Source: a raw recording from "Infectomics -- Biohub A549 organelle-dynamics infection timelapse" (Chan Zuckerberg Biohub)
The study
Live A549 human lung adenocarcinoma cells carrying a fluorescent organelle reporter were imaged in 3D over time on Mantis, a correlative label-free and light-sheet microscope, either uninfected or after infection with Zika or dengue virus. With this marker, the record lists 12 uninfected fields (wells B1, B4) and 12 dengue fields (wells B2, C4).

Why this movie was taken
It is one of many fields in a systematic collection, not chosen for what it shows. Dengue virus was added at MOI 5; this is well B2. Top panel: light-sheet fluorescence, green = TOMM20 (mitochondria). A viral sensor (magenta) is listed, but this well shows only background there, so its cells appear to lack it; no channel reports which cells are infected. Bottom panel: label-free phase of the same field, one plane. 50 frames, 28 min apart, 4.5 to 27.37 h after infection (taking the archive's 'hours post perturbation' as the first frame); 0.189 µm per pixel. Fluorescence is a projection that may not span the whole cell depth, reduced in size, at fixed contrast with gamma 0.7; the brightest parts can saturate. Bleaching, drift and focus are uncorrected. Other B2 fields may overlap this one.

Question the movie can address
Do mitochondria, cell shape and cell behaviour change over this period after dengue virus is added, and if so how, compared with uninfected fields?

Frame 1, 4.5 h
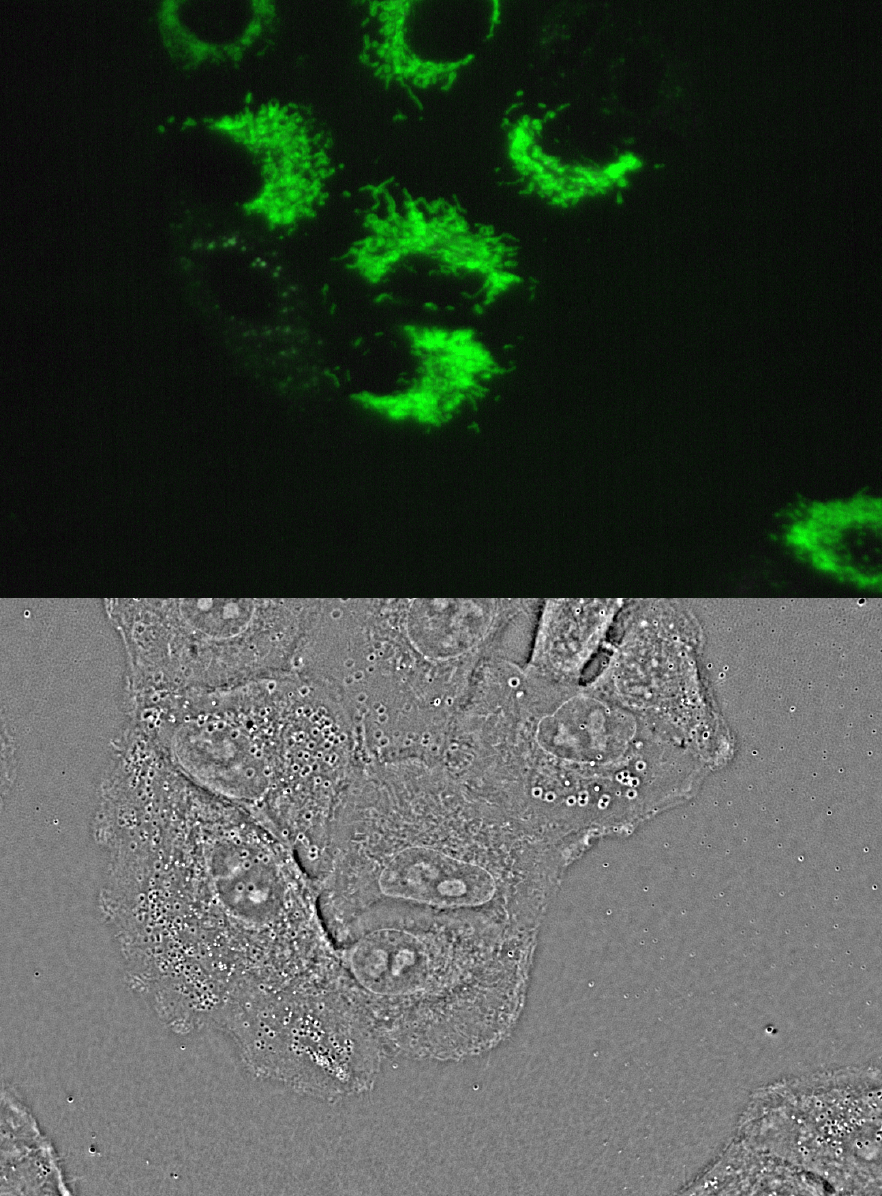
These A549 cells form a small epithelial island, joined along their sides and spreading thin lamellae onto bare substrate at the free edge. TOMM20, a receptor subunit of the import complex on the outer mitochondrial membrane, reports where mitochondria lie and how they are shaped; it does not report their membrane potential. Mitochondria normally keep fusing, dividing and moving along microtubules, matching energy supply to demand. Dengue enters by endocytosis and replicates on remodelled ER membranes. In other work, its proteins have been reported both to elongate mitochondria by blocking fission and to cleave mitofusins, and infection can consume lipid droplets, so the direction of any change here is open.

At 4.5 h the cells look healthy: they are flat and attached, with smooth nuclear outlines and distinct nucleoli. Mitochondria crowd to one side of most nuclei in dense crescents, probably around the microtubule-organizing centre, with separate short tubules reaching outward. The large cell at the island's left edge carries many refractile granules, probably lipid droplets, but shows only faint puncta, so it probably expresses little reporter rather than lacking mitochondria. Viral output is probably still low this early, and nothing identifies infected cells, so this serves as an early reference, not an uninfected baseline.

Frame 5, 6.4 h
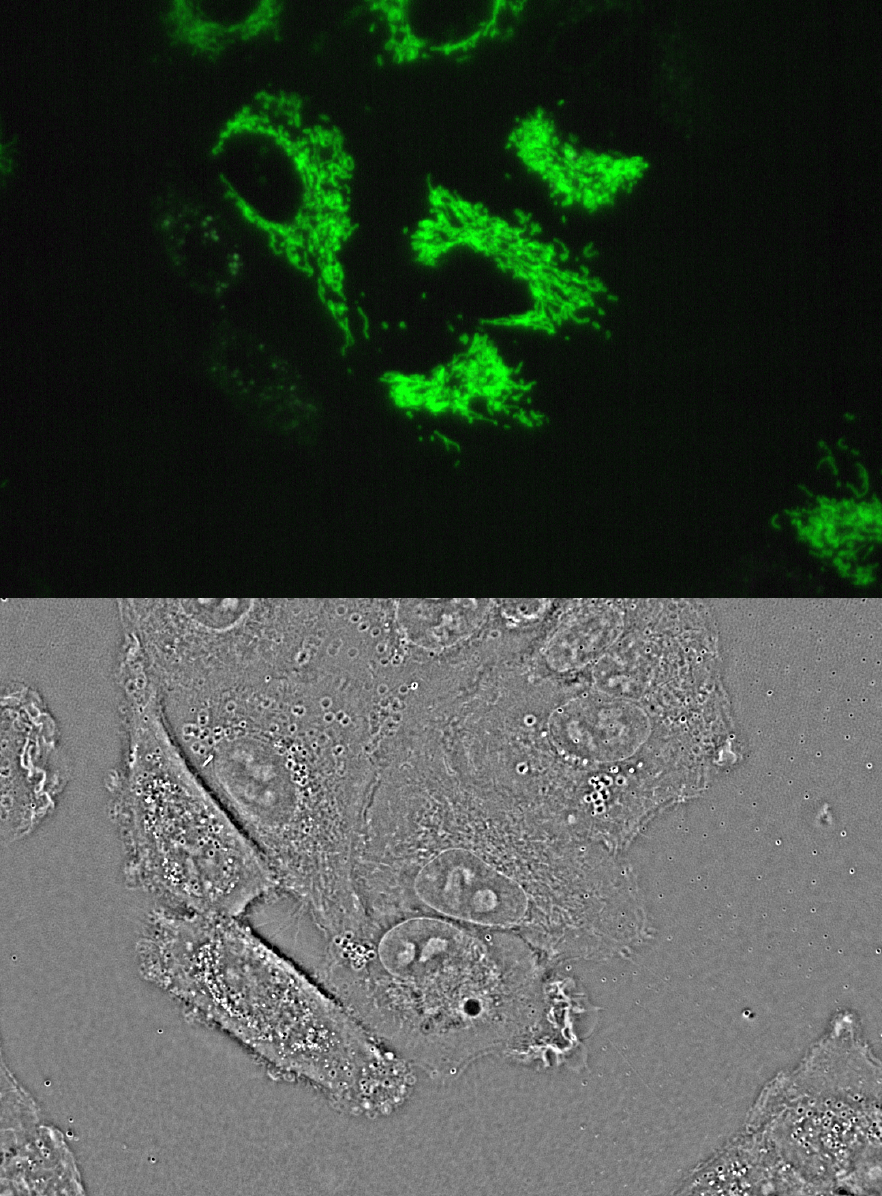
The dim, granule-rich cell at the island's edge divides. It is still spread at 5.0 h, rounds up into a ball held by fine retraction fibres at 5.4 h, and is two cells by 5.9 h. By 6.4 h both daughters have re-attached and elongated, sharing the granules. At least this cell was therefore not arrested, though its infection status is unknown. Both daughters stay dim, supporting low reporter expression; their sparse puncta may partly be autofluorescent granules. The narrow, refractile pair at the upper margin, perhaps also recent daughters, flattens and closes its gap.

The undivided neighbours repolarize. The central cell extends a lamella outward, and its mitochondria stretch toward it, probably along microtubules; the cell beside the daughters also draws its mitochondria into a tail. Tubules persist, with no sign of general fragmentation. The lowest cell now ruffles strongly and contains a round, phase-dark body, possibly a macropinosome. All this fits ordinary proliferation and motility and needs no viral explanation.

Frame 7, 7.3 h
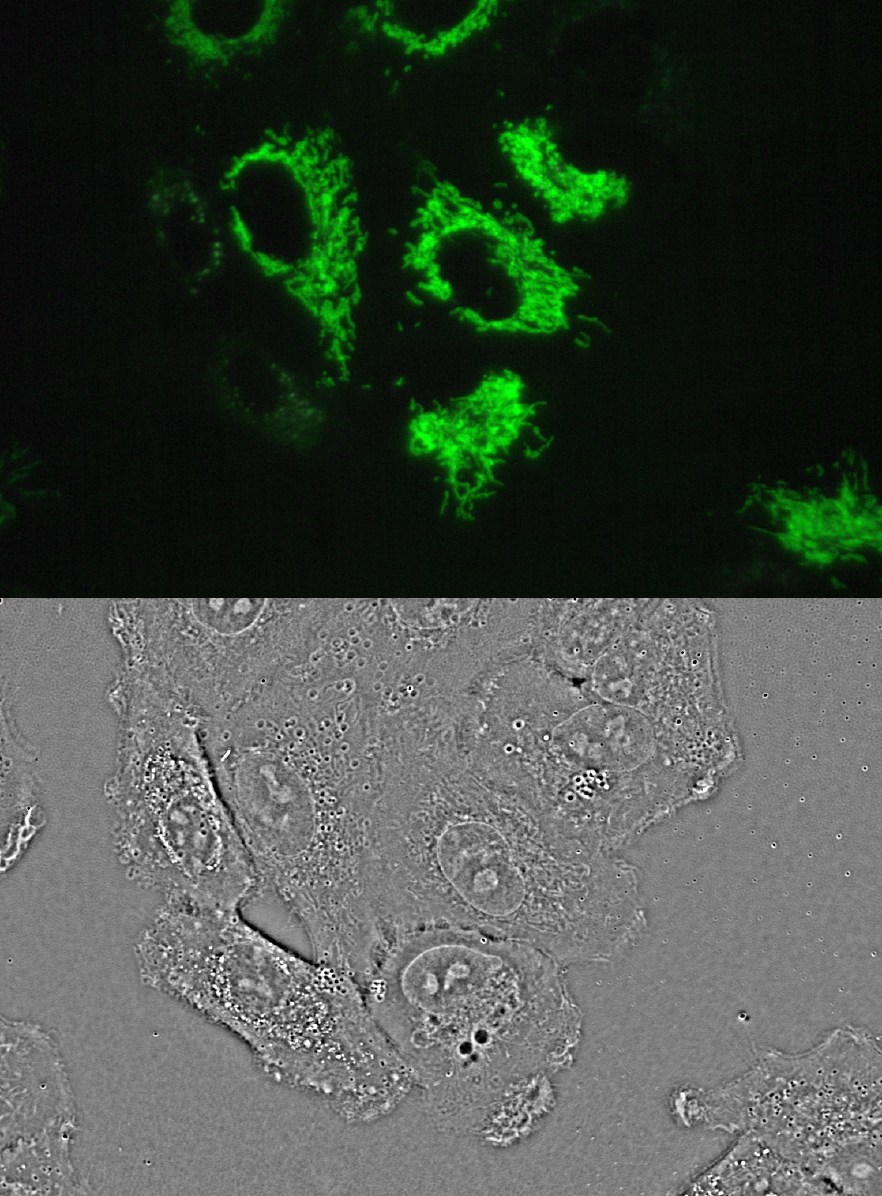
The lowest cell swings its migratory front round, and its mitochondria follow. By 6.8 h its ruffle has moved from the outer flank to the lower margin, leaving spiky, probably retraction, fibres behind. The mitochondrial mass is still compact then; by 7.3 h tubules fan out toward the new ruffle, probably carried along reoriented microtubules, though one case at 28-min sampling cannot establish cause. The single phase-dark body gives way to several small ones, then two larger ones. Such turnover beside an active ruffle strengthens the macropinosome reading, with no pinching-off seen.

In the central cell, the mitochondrial crescent closes into a near-complete ring as the nucleus turns and becomes rounder. The neighbour beside the daughters keeps its mitochondrial tail. The daughters flatten further and show clear nuclei and nucleoli, as expected after mitotic exit; the upper one gathers its granules around the nucleus.

Tubules remain abundant, so these are rearrangements rather than fragmentation, and nothing here points specifically to dengue.

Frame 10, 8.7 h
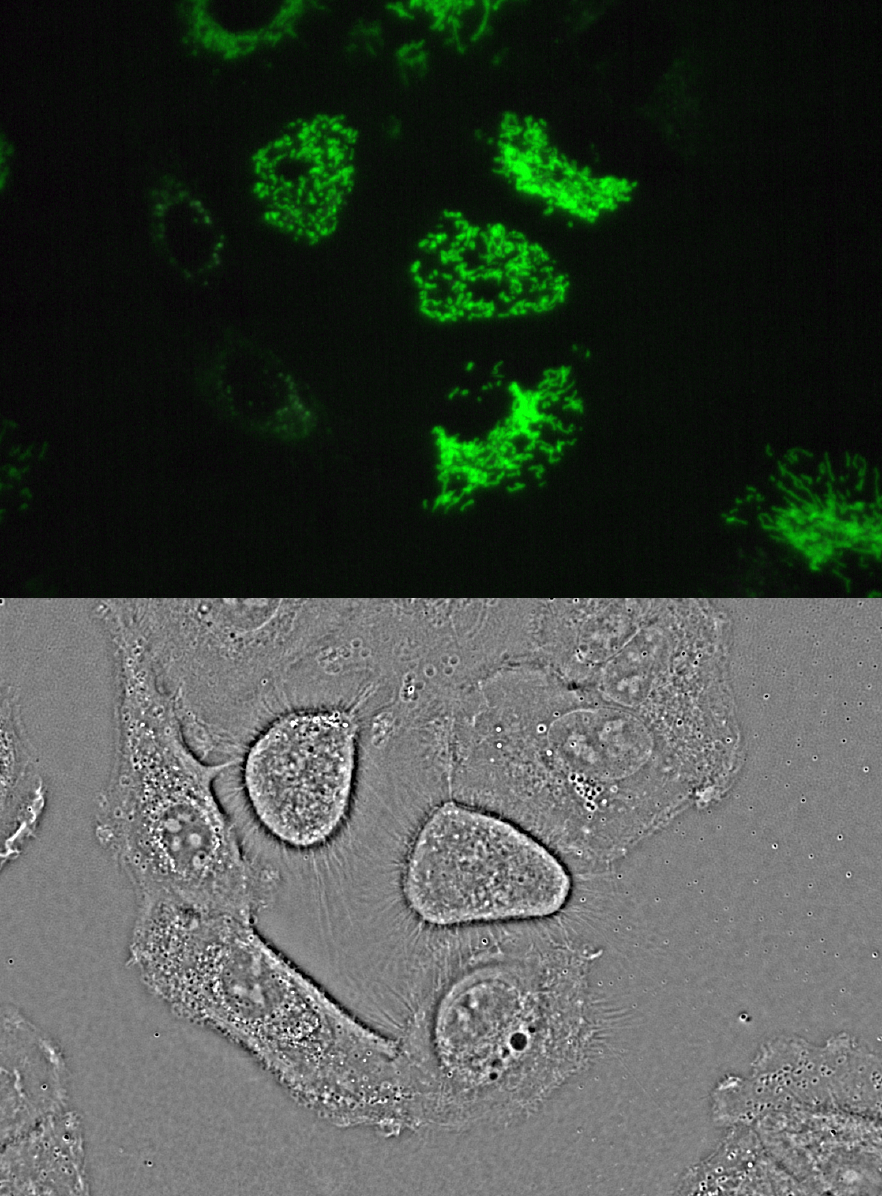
The two bright neighbours, the central cell and the one beside the daughters, are very probably entering mitosis. Both are still flat at 8.2 h, with tubular mitochondria ringing a clear nucleus; by 8.7 h both have pulled in their lamellae and rounded on fringes of retraction fibres, exposing substrate between them. Their nuclear outlines and nucleoli are gone, and short mitochondrial pieces are spread across the former nuclear area, consistent with nuclear envelope breakdown. In other cells, CDK1-driven Drp1 activity fragments mitochondria at mitosis, which helps share them between daughters. So this should not be scored as a dengue effect. Cell death is less likely without visible blebbing, but division has not yet been seen.

The lowest cell keeps its nucleus and nucleoli. Its ruffle, still active at 8.2 h, is gone by 8.7 h, leaving a spiky, retracting margin, and its mitochondria now look more broken up toward that side; this could precede rounding. Its vacuoles persist, one enlarged. Long tubules still radiate in the lower-right cell, so the fragmentation is cell-specific.

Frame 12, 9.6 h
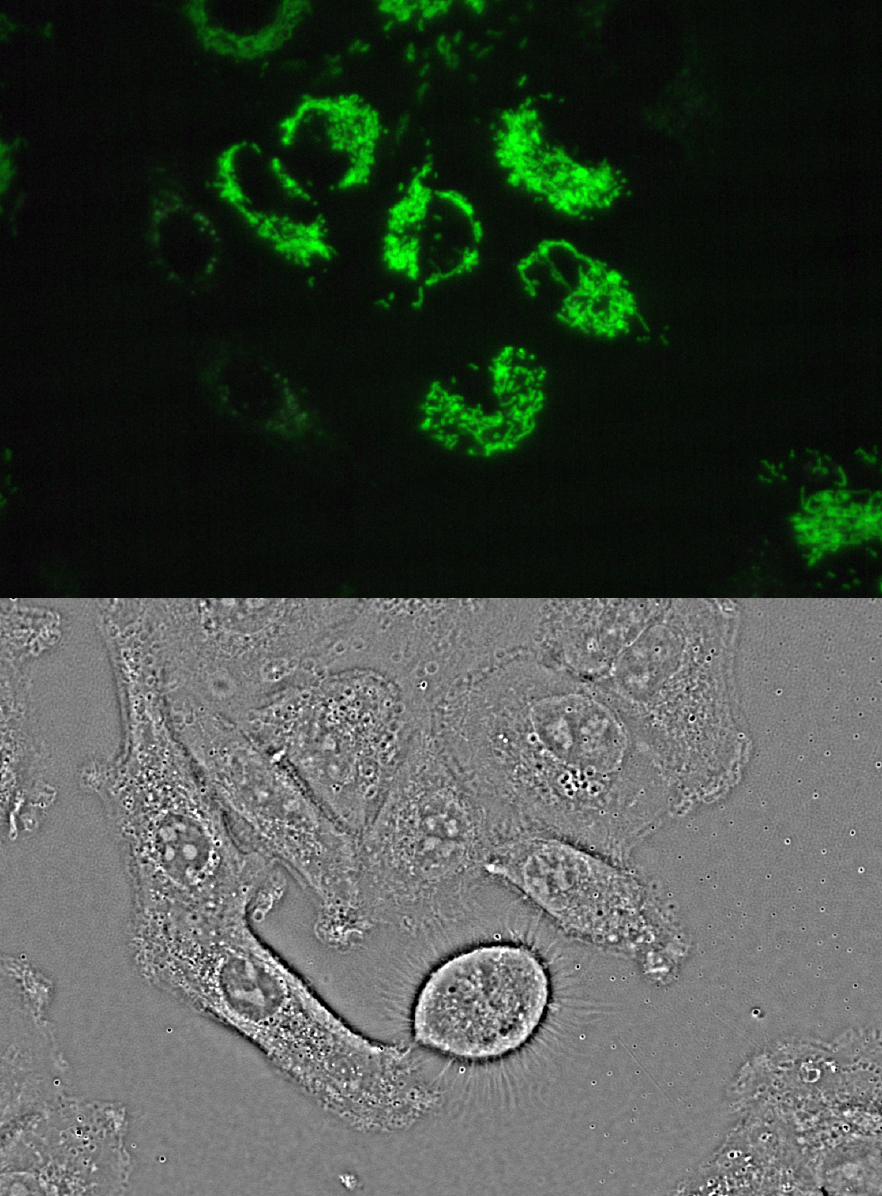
Both rounded neighbours complete division, confirming the mitosis reading and arguing against death or arrest. By 9.2 h, the central cell is two round daughters meeting at a narrow contact, while the other pair is already re-spreading. By 9.6 h, all four daughters have flattened and regained clear nuclei with nucleoli. Each daughter inherits a substantial bright mitochondrial mass, and the scattered pieces have become perinuclear crescents and thin tubules curving around the nuclei. Renewed fusion as mitotic Drp1 activity falls probably contributes, along with the nuclei pushing mitochondria aside. The fragmentation was therefore brief and reversible.

The lowest cell now rounds too. At 9.2 h its body has already drawn into a dome, leaving fine fibres where its lamella was, and its nucleoli have become hard to make out, yet long mitochondrial tubules still reach past the dome; rounding here starts before most of the network shortens. By 9.6 h it is a ball on retraction fibres, with shorter mitochondria in a horseshoe around a cleared area. This is probably early mitosis, but the cleared area could be an intact nucleus or a forming spindle. Proliferation continues in this island, though which cells are infected remains unknown.

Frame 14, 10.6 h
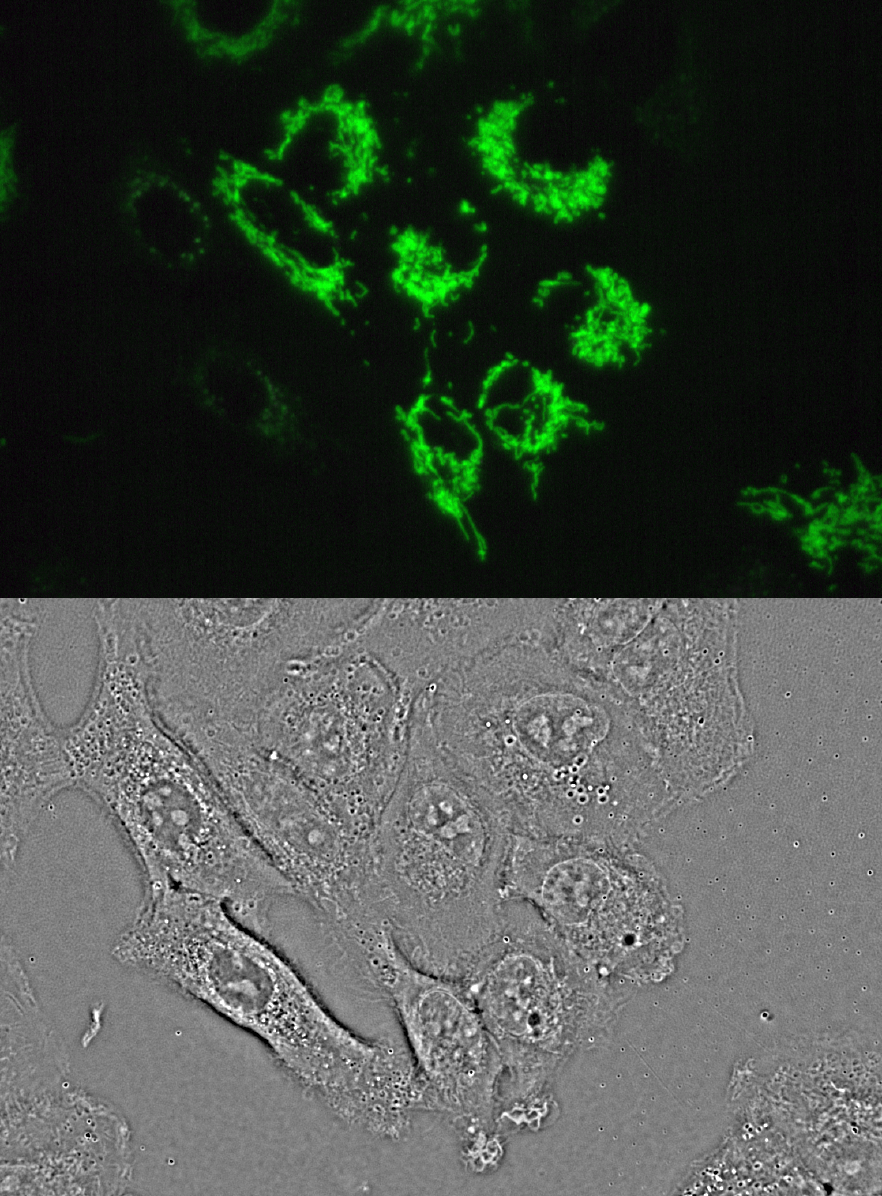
The lowest cell has divided, confirming that its rounding was mitosis. By 10.1 h it is two daughters, one still compact and the other already spreading. Separation that soon suggests it was well into mitosis at 9.6 h, so the cleared area was more likely spindle and chromosomes than an intact nucleus. By 10.6 h both daughters are flat, with clear nuclei and nucleoli, and their short mitochondria have become longer tubules encircling the nuclei. This repeats the recovery seen in the earlier pairs, probably through renewed fusion and microtubule regrowth. Both ruffle at the outer margin, and one sends long tubules toward its ruffle.

The earlier daughters keep spreading and sealing against neighbours. In two, the thin mitochondrial arcs around the nuclei open as mitochondria gather to one side, probably re-establishing interphase polarity. The upper dim daughter broadens its contact with the cell at its left. Through 10.6 h, division and mitochondrial remodelling continue without an evident dengue-specific defect, though infection status remains unknown.

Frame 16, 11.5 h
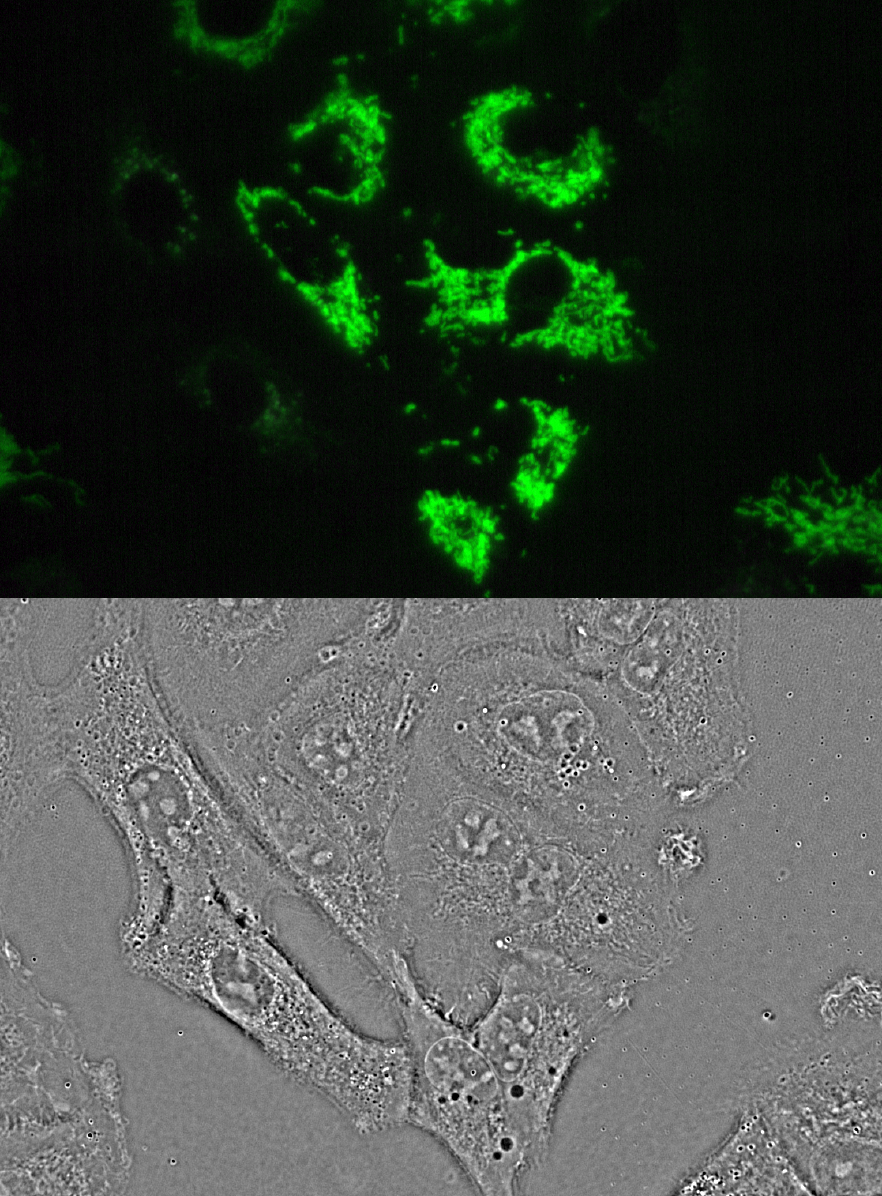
The newest daughters, from the lowest cell, repolarize for interphase as they elongate outward together. Their perinuclear mitochondrial rings thin at 11.0 h, and by 11.5 h they have become compact masses on the outward side of each nucleus, leaving a few short pieces behind. Microtubule-based transport probably gathers them, repeating what the earlier daughters did; crowding makes tubule length hard to judge, so this is not evidence of fragmentation. Both cells keep clear nuclei and nucleoli, and their phase-dark vacuoles have become more prominent, consistent with continued fluid uptake at the ruffling edge.

The central cell's two daughters draw back together: their nuclei, about 28 µm apart at 10.6 h with a visible edge between the cells, are roughly 15 µm apart by 11.5 h. Their separate mitochondrial masses now meet around one nucleus. Crowding or overlap of the sisters is the simplest reading; the boundary between them is indistinct, so reunion into one cytoplasm cannot be excluded. The elongated neighbour also shifts mitochondria to one pole. No cell divides or dies here, and nothing separates a dengue effect from post-mitotic reorganization.

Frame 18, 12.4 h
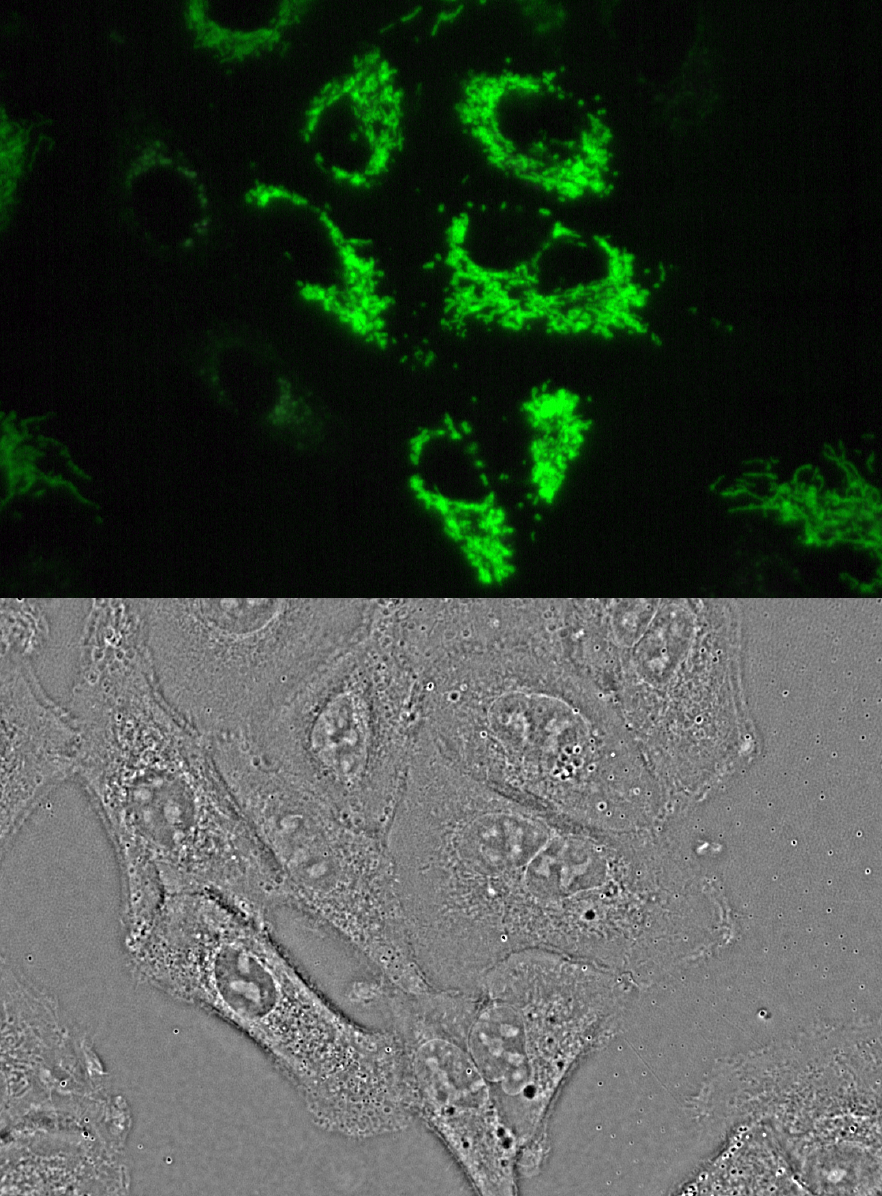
The two close-set daughters now look increasingly like one binucleate cell. Their nuclei press together by 12.0 h, about 12 µm apart, and mitochondria that had met around one nucleus merge into a continuous band beneath both by 12.4 h. I can follow no cell boundary through that band, and a single broad lamella spreads beyond it toward the free edge. They are sisters, the pair born when the central cell divided at 9.2 h, so the likeliest route is late cytokinetic failure, with the intercellular bridge reopening after both had flattened; fusion of two fully separated sisters would look similar. My earlier preference for overlap now looks weaker, though one phase plane could miss a thin boundary. Uninfected cancer cells also become binucleate, so this is not a dengue signature.

Elsewhere, mitochondrial polarity stays fluid. One newest daughter regains a broken perinuclear ring while keeping its outward mass, so that gathering was only partial. The elongated neighbour's ring opens to one side, while the cell at upper right nearly closes its crescent. The newest daughters' large vacuoles shrink or become fewer, consistent with macropinosome turnover. Tubules persist, and no cell divides or dies.

